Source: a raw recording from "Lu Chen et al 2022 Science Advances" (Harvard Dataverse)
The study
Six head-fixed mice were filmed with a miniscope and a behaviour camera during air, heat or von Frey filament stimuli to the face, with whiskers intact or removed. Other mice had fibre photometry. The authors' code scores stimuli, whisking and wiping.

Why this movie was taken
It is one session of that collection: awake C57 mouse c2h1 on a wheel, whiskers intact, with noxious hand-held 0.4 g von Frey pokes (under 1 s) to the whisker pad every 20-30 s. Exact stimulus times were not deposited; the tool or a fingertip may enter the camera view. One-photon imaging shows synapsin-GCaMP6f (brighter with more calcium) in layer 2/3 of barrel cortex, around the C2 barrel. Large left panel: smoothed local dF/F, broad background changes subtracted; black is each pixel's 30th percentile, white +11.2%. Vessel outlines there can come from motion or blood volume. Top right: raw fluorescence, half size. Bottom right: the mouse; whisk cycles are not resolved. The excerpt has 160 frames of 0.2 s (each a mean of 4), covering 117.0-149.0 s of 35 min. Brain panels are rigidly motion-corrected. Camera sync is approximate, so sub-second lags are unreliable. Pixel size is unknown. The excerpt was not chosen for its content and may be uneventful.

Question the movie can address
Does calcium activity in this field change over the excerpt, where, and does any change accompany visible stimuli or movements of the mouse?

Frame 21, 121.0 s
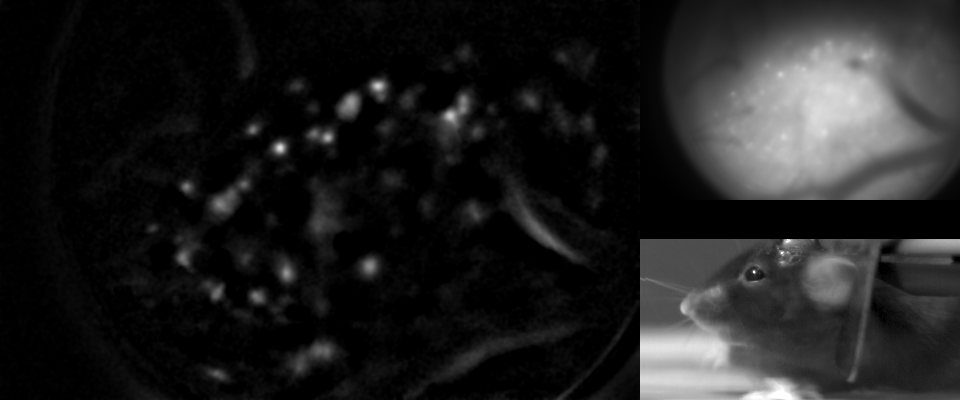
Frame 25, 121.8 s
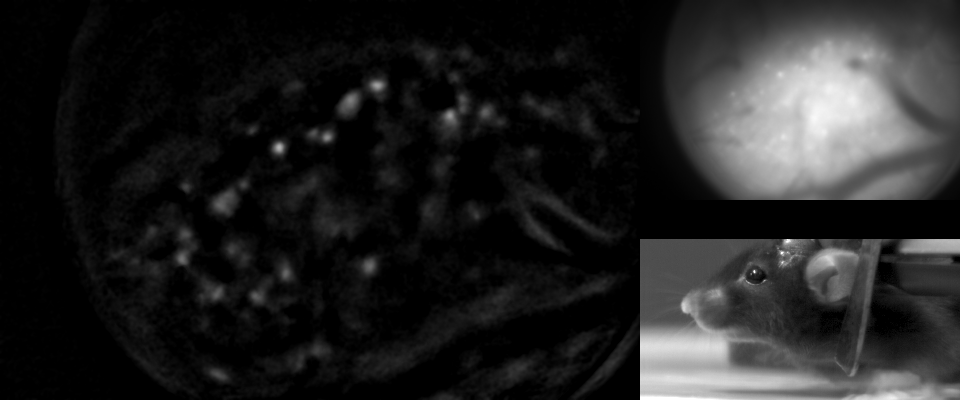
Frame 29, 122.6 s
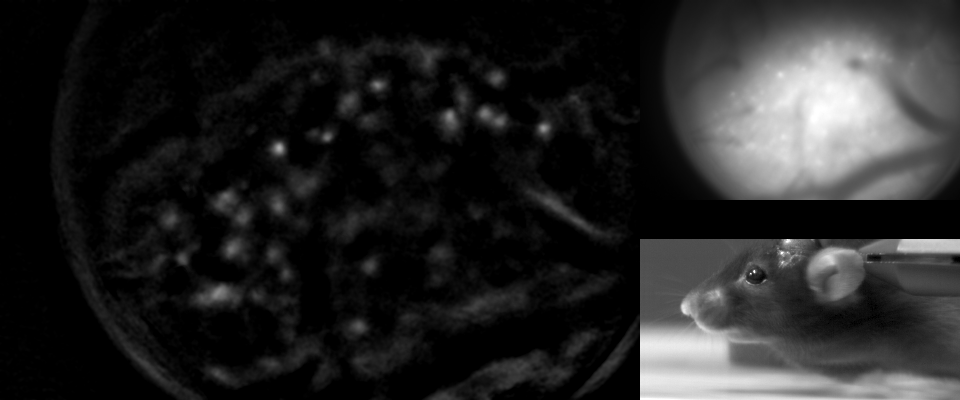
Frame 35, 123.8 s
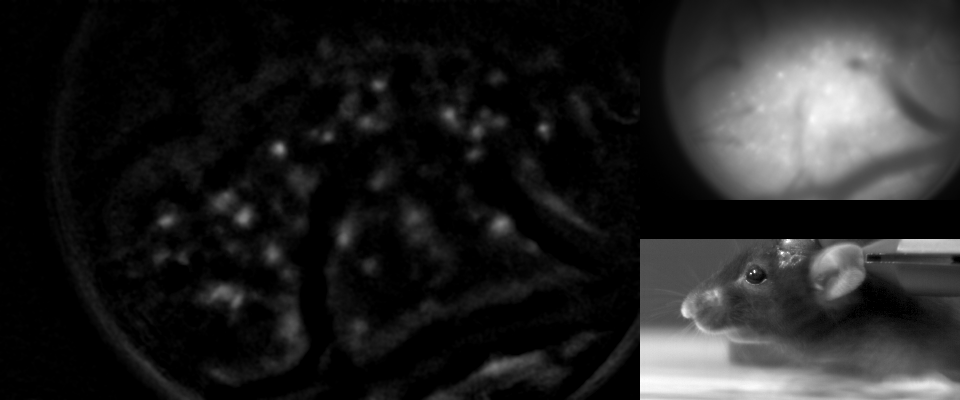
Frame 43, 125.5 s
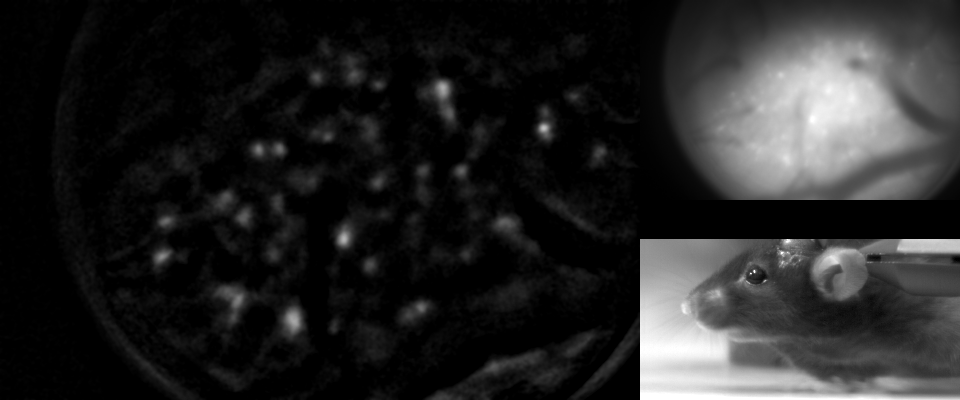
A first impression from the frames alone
The field-wide rise is transient although stepping continues. Seen: raw fluorescence peaks near 122.6 s, then falls by about 8% by 123.8 s while trunk and forelimbs keep moving until about 128.5 s. The vertical vessel darkens as the field dims. A signal following running itself should last longer. Inference: an onset, startle or arousal transient in neuropil calcium may be cut back by later blood absorption; movement-onset artefact could give the same biphasic shape. The second run, much shorter, has a rise of similar size, which also suggests that amplitude does not follow run duration.

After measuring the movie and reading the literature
Running glow dips as a vessel darkens, then persists
In one mouse that bolted after a touch to the face, the touch cortex brightened by about 15%, dimmed by about 10% within two seconds as a blood vessel darkened, and then stayed brighter than before until the run ended.

No control in this dataset excerpt separates calcium from blood absorption or axial movement, so the cause is inferred. What is seen is two runs in one mouse.

A still mouse is touched near the nose by a filament and bolts. Its barrel-cortex field brightens by about 15% over 1.6 s, then loses about 10% over the next 1.6 s although stepping continues. The first reader saw this correctly. The headline, that the rise is transient, goes too far: from 124 s to the end of stepping near 129 s fluorescence stays about 7% above its pre-run level, and then sinks below it. In the second run too the elevation lasts to the end of stepping (2 of 2), but the dip is only 2-4%.

The central vessel offers a clue to the dip. Its depth relative to tissue doubles, from 3.9% to 8.0%, and is greatest at the dip in both runs rather than when tissue is brightest. Over the whole field, vessel contrast trails fluorescence by 1-3 s in three of six mice (significance untested). That suits activity-driven vasodilation, since blood absorbs both excitation and emission. Against it, fitted vessel width is greatest at the fluorescence peak, the vessel darkens again near 130 s without a fluorescence dip, and three mice show no clear lag. A decaying poke or startle response could explain as much. I give about even odds that blood volume accounts for a third or more of the fall. Sharpness falls about 6% at the bolt, so focus may add. A lamp change would not give the uneven, vessel-imprinted rise.

The poke confounds running. In the second run about half the rise precedes stepping while the filament is in view, so amplitude cannot be compared with run duration. Across six mice a fall of at least 8% follows 5 of 12 pokes, but without the main movie neither rise nor fall beats circularly shifted data (p=0.49 and 0.095), and h4 shows no fall. Swings of 5-8% without obvious cause are common.

The parts are in print. Nearest is PMC7556878, where pan-neuronal calcium and blood volume rise together during locomotion and GFP mice served to correct absorption. Barrel-cortex layer 2/3 calcium persists after run onset (PMC6565743), and GFP alone changes at locomotion onset (PMC12119086). The source paper could not be found; the record does not report this. The practical lesson is that uncorrected one-photon field averages should not be read as pure calcium around running onset.

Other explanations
1. Mainly neural: a brief poke/startle response decaying onto lower running activity. For: the filament touches the face just before the run; fluorescence rises before stepping in run 2; h6, apparently walking both before and after its poke by eye, falls about 9%. Against: vessel depth peaks at the dip in both runs. About 35% as the main cause.
2. Movement or defocus at the bolt. For: sharpness falls about 6% at 121.4-122.6 s and the vessel looks widest then. Against: xy shift is tiny, and sharpness recovers while stepping continues. About 12%; axial shift unmeasured.
3. Lamp or light leak. Against: the rise is spatially uneven (IQR 12-18%) with vessels imprinted. Under 3%. The dip is more uniform than the rise, which excludes this less well for the dip.
4. Spontaneous fluctuation. Other movies swing by 5-8% without obvious cause, so a single 10% dip cannot be fully separated from this.

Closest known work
Nearest: PMC7556878 (opened at passages). GCaMP6s photometry with blood volume in somatosensory cortex; calcium and blood volume both rise with locomotion (hSyn correlation 0.54), arterial dilation is sustained, nNOS-neuron calcium is sustained, and GFP mice were used to correct absorption. Differs: photometry, forelimb/hindlimb cortex, no poke.
PMC12119086 (opened): GFP changes at locomotion onset from haemodynamic occlusion, two-photon and widefield. In L2/3 V1 the two-photon change is a transient increase of about 1%. Same: onset fluorescence can be non-neural. Differs: V1/ACC, GFP.
PMC6565743 (opened): barrel-cortex L2/3 and L5 calcium rises at run onset and persists several seconds. Differs: two-photon somata; no notch in the passages read.
PMC9010417 (opened): locomotion and whisker stimulation raise haemoglobin in whisker cortex, roughly additively.
PMC11931294 (opened): locomotion haemodynamics by vessel compartment in whisker cortex.
Left as new: only this one-mouse overshoot-dip-plateau shape after a poke, which needs no new principle.

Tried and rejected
Poke-aligned rise and fall: p=0.036 and 0.037 with h1, 0.49 and 0.095 without, so h1 drives them. Late fluorescence drop (1.2-3 s): p=0.64 with h1, 0.068 without; vessel-contrast drop p=0.028 with h1, 0.11 without. Contrary events: no fall in h4 (both pokes) or h2 second poke (-0.7%); h3 second poke falls from the start without a rise. Local dF/F means not used as calcium because vessels dominate in h3, h4 and h6. Poke frames were set by eye from tool withdrawal and are uncertain, especially in h2. Pixel motion in other movies is dominated by the hand, so stepping there was judged by eye. Not run, to stay within the call limit: significance of the vessel lag correlations.

